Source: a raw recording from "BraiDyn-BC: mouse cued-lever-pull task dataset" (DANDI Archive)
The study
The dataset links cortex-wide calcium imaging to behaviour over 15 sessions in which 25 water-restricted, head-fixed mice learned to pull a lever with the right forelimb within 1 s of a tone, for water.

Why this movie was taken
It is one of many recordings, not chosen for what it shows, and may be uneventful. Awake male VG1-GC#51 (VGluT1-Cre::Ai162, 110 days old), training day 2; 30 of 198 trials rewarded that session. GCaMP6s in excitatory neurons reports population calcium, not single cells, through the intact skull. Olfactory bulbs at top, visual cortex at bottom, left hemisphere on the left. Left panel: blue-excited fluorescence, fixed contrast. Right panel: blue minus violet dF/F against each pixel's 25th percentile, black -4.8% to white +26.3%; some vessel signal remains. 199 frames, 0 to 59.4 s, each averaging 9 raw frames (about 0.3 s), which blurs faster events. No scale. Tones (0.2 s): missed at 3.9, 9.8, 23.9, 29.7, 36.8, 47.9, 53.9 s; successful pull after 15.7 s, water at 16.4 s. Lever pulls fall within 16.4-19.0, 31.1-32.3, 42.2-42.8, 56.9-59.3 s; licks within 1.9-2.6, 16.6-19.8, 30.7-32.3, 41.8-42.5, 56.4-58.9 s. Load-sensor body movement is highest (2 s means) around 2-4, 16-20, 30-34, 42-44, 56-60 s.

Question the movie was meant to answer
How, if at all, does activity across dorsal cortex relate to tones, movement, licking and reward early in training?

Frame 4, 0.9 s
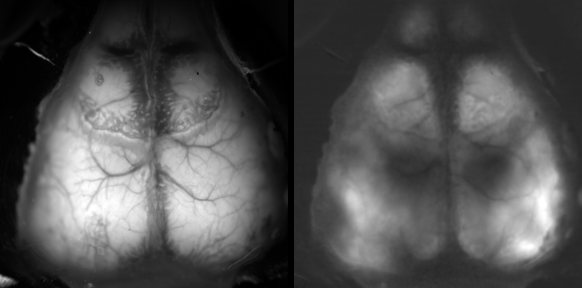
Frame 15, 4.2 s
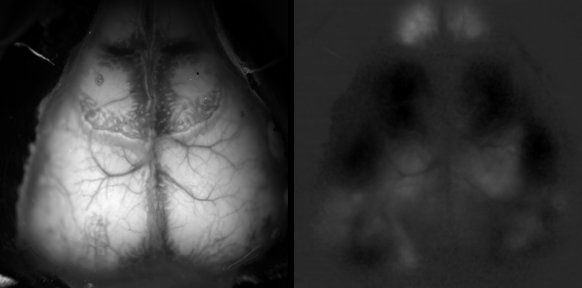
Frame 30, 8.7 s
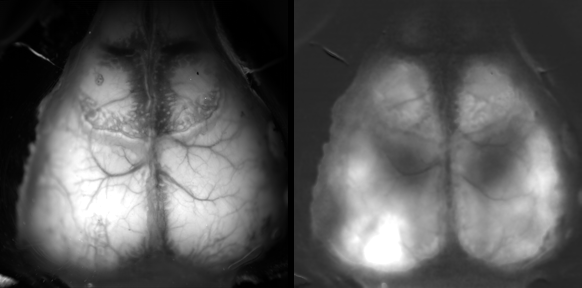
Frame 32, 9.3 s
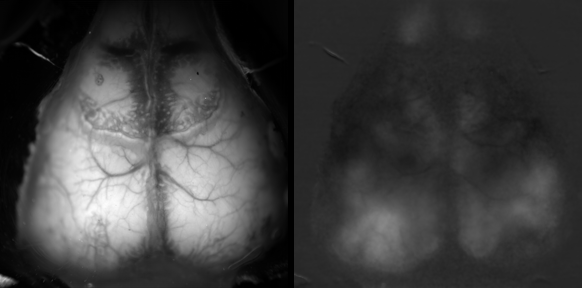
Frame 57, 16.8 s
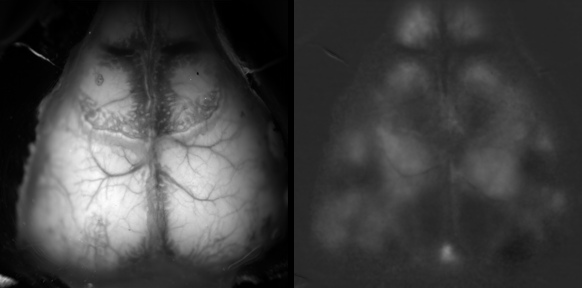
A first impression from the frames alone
Abrupt bilateral surges of about 0.3 s that collapse as fast: population bursts or line-specific epileptiform events. Seen: at 0.9, 8.7, 27.0, 38.1, 41.4 and 48.6 s, among others, most of dorsal cortex brightens in both hemispheres within a frame or two. It often collapses within a second to or below baseline (1.5, 9.3, 27.3, 39.0, 49.2 s). Earlier notes found the raw fluorescence change equally large. Known: some GCaMP6 transgenic lines show brief, large, symmetric interictal-like events, while quiet-wake synchrony also recruits both hemispheres. Inference: the all-or-none look and fast fall for GCaMP6s need an explanation. The changing lead area (left visual at 8.7 s, posterior at 48.6 s, right barrel at 41.4 s) fits one stereotyped discharge less well. This matters for any study using this line.

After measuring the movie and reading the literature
Brief whole-cortex calcium flashes in some clips
In three of six one-minute clips, from two of four mice, nearly all of the upper brain surface lit up on both sides for about half a second and faded again, usually when the body was fairly still; the flashes are real, but without electrical recordings we cannot tell normal low-arousal synchrony from abnormal epilepsy-like discharges.

What cannot be settled comes first. Telling epileptiform discharge from normal synchrony needs LFP, and telling state from twitch needs pupil, whisker and face video at the full frame rate. None was available here, and one test went against my preferred reading.

The surges are real. Nine times in a minute nearly the whole dorsal cortex brightens in both hemispheres, by 6-14%, for a measured 0.5-0.7 s. The blue fluorescence shows them, the inferred violet change is about 1% or less, the brain does not shift and the olfactory bulbs barely change. Averaging to 0.3 s broadens and lowers events but does not create them; it makes the true duration uncertain. Two of the first reader's examples (8.7, 41.4 s) are too broad to count as sharp, and 56 s is a slow rise with movement.

Sharp surges occur in 3 of 6 clips and 2 of 4 mice, 34 in all. The same mouse on day 15 and two other mice have none at 5%, though lowering the cut-off to 4% finds three.

My best guess, about 50%, is synchronous activity of a low-arousal cortical state. Twenty-two of 34 surges fall in low-movement periods, above chance in two clips and in the same direction in the third. In two clips they follow deeper dips than other peaks, but not in mouse #129. Their maps vary widely. Bilateral rest-related activity is known. The link is loose: on day 5 five of six surges fall in lick or pull epochs, close to lever onsets, fast fluctuation does not track movement in main, and #60 shows the opposite relation.

An interictal-like origin (about 30%) remains open. The events are brief, tall, bilateral and occur at published rates, and their maps are more alike than those of other peaks in all three clips, although choosing whole-cortex events favours that. Against it, single maps correlate as low as 0.11 in the main clip, sizes are graded in #129 and all 19 of its surges are strongest in posterior cortex, whereas the published events were largest antero-laterally.

The nearest paper opened is PMC5604087. The dataset's own paper says its animals showed no such aberrant activity, citing Fig. S2a,b, which I could not see. What is left as new is small: a description of whole-cortex surges in some clips of this cross. That they would dominate correlation measures is an inference.

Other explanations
1. Line-related interictal-like events, about 30%. For: narrow, tall, bilateral events near 10% dF/F, 0.15/s (main) and 0.32/s (129d3), within the 0.1-0.5 Hz of PMC5604087; maps more alike than other peaks. Against: minimum map r 0.11 (main) and -0.04 (#129); graded sizes in #129; posterior/visual dominance in all 19 #129 surges, where that paper found events largest antero-laterally; none in the same mouse's day-15 clip; the authors report none. Untested: LFP.
2. Movement, startle or twitch, about 15%. For: day 5, 5 of 6 within 0.45 s of a lever onset (expected 1.6, p=0.015, post hoc). Against: 0 of 9 in main, 6 of 19 in #129 (expected 5.1, p=0.38). Whisking and facial movement untested.
3. Tone response, about 2%: 3 of 9 within 1 s of a tone in main (p=0.19), 0 of 6 day 5, 2 of 19 #129 (p=0.52).
4. Projection, averaging, blood flow, motion or illumination, about 3%: see observation. The violet channel was inferred from the two panels, not seen.

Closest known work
PMC5604087 (opened), the nearest. Same: brief, large, bilateral wide-field flashes in GCaMP6 lines at about 0.1-0.5 Hz, found as a narrow, tall cluster, with no obvious behaviour. Differs: LFP evidence, stereotyped within a recording, mainly antero-lateral, mostly Emx1/Ai93. Related crosses: Slc17a7-Cre;Camk2a-tTA;Ai93 1/5, Slc17a7-Cre;Ai95 0/7. Ai162 is not in the tables read.
PMC12307678 (opened): this dataset; reports no aberrant events.
PMC10592480 (opened): larger, bilaterally symmetric fluctuations at low arousal, mainly anterior lateral frontal, Thy1-jRGECO1a; anterior and posterior cortex decouple, unlike these whole-cortex surges.
PMC10089924 (opened): low arousal goes with bi-hemispheric low-frequency LFP synchrony in visual cortex; no whole-cortex maps.
PMC5550430 (abstract only): drug-induced focal interictal events in mouse V1.
Left as new: only the description of such surges in 3 of 6 VGluT1-Cre::Ai162 clips.

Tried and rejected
Motion, illumination, saturation, inferred violet change: do not explain the surges. Tone locking: not significant. Lever locking: only day 5, post hoc. One identical discharge: not supported, but fully independent maps are not supported either. Surges only outside licks and pulls: fails in day 5. Rebound from a dip: main and day 5, not #129. A constant property of the line: 3 of 6 clips have none at 5%. Tests are many, uncorrected, and use short clips. PMC6086366 and the supplement were unavailable. Ten searches (titles and abstracts only) gave no report of epileptiform events in this cross.

